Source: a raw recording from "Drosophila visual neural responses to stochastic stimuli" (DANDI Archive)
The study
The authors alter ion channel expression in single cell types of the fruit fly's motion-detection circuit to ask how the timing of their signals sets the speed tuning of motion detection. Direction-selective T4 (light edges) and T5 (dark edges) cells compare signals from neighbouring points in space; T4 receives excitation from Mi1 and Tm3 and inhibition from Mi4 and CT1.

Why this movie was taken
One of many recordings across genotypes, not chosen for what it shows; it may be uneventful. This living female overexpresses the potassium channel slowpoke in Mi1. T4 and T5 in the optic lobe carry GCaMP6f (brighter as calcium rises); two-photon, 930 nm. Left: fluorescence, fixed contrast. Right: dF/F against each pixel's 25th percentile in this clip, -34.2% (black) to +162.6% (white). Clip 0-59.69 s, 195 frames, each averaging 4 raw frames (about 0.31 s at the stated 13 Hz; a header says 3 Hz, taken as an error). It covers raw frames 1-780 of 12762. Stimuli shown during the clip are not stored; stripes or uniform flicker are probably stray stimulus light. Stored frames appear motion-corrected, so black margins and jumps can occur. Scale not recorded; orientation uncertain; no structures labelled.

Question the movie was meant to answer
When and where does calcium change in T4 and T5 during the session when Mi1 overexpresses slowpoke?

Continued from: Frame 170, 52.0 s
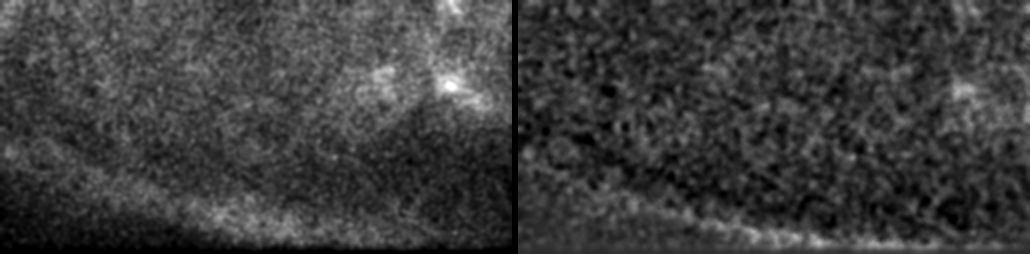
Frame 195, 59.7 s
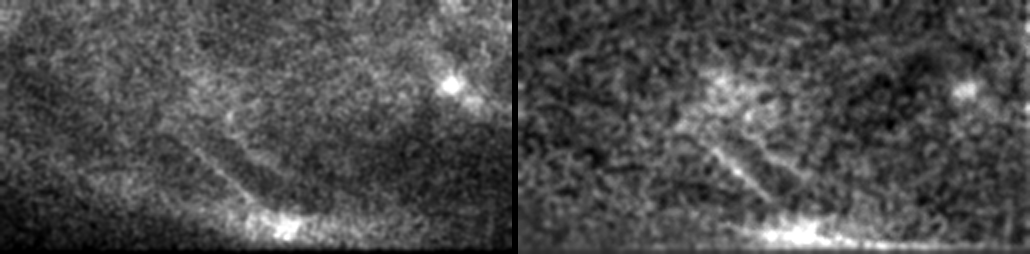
A third strong T4/T5 response that includes the band begins by 59.4 s, and its first steps run in the first wave's direction. At 59.4 s a faint inner glow appears and the band is brightest toward the end nearer the far-side processes, although a displaced rim adds to it there. By 59.7 s a band segment farther from those processes and an inner cluster of foci are well above reference and brighter in raw fluorescence. Two thin, parallel processes slant between them. One is beaded and nearly reaches the active band, the clearest support yet that axons link two maps of visual space, although continuity within single cells is unproven.

The places active at 59.4 and 59.7 s nearly match those at 11.4 and 11.7 s, so the stimulus sequence may restart after about 48 s. The clip ends after this first step, so the rest of the travel cannot be seen.

The branch nearer the inner neuropil dims below reference as the other stays bright at a compact focus that has grown since about 57 s, so a focus shift may contribute there. Earlier, the short inner process comes and goes from 53.2 to 58.2 s and is clearest at 57.8 s, perhaps one sporadically active cell. Without stimulus records, slowpoke's effect remains untested.

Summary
T4 and T5 compute motion direction by comparing signals from neighbouring points in space, so a moving edge should activate neighbouring cells in turn. GCaMP6f shows mostly quiet neuropil broken by brief calcium rises that travel. From 11.1 to 13.2 s a wave passed along the curved band, away from the far-side branches, while inner processes lit in parallel; each site was bright for about 0.3 to 0.9 s. An inner-only wave took the same direction from 23.4 to 24.0 s. A second band wave ran the opposite way, toward the far-side branches, from 33.5 to 35.4 s, and an inner-only wave followed in that reversed direction from 46.8 to 47.4 s. A third band response began by 59.4 s, with its first steps matching those of the first wave 48 s earlier. Between these, the far-side branches were active more slowly and in place (13 to 18 s, 25 to 31 s, 36 to 38 s), partly mixed with movement. Edges or bars moving in two opposite directions are the likeliest drive for the waves. Tissue shifts explain the early rim signal and several weaker events.

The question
The movie answers this partly. It shows when and where calcium changes: band and inner neuropil together at 11.1 to 13.2, 33.5 to 35.4 and from 59.4 s, and inner neuropil without the band at 23.4 to 24.0 and 46.8 to 47.4 s. Three other flies from the dataset, two with slowpoke in Mi1 and one labelled as a control with no target cell type, respond in the same five periods, and in each the travel at about 34 s is opposite to that at about 11 to 12 s. The timing is therefore probably set by a shared stimulus sequence, not by slowpoke or chance activity. The movie does not separate T4 from T5, identify layers or link responses to known stimuli. It says nothing about how slowpoke in Mi1 changes speed tuning, which needs stimulus times, several speeds and matched controls.

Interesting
1. The same band is crossed in both directions. It probably holds cells with opposite preferred directions, as a dendritic layer would: the four T4 subtypes occur in every column, with intermingled dendrites (PMC13096777). Confidence is moderate; two unresolved lobula plate layers or weak direction selectivity could look alike. Imaging single subtypes during opposite motion would test this.

2. Events with the band alternate with events without it, about 11 to 13 s apart. T4 answers brightness increments and T5 decrements (PMC5582866), so bright and dark edges may be alternating, with the band holding one type's dendrites and the inner neuropil receiving both. The far-side branch lights first or last in the inner-only waves, so it might hold the other type's processes. Confidence is low to moderate. T4-only and T5-only drivers with time-stamped edges would decide.

3. Thin processes lie between band and inner neuropil at 33.8 and 59.7 s, and may be axons joining dendrites to terminals. I am fairly confident of the paired activity, less so of the link. Sparse labelling with volumetric imaging could trace single cells.

4. Far-side branches stay active for a second or more, while wave sites are brief. Sustained drive is possible, but movement contributes, so confidence is low. A calcium-insensitive reference label would separate the two.

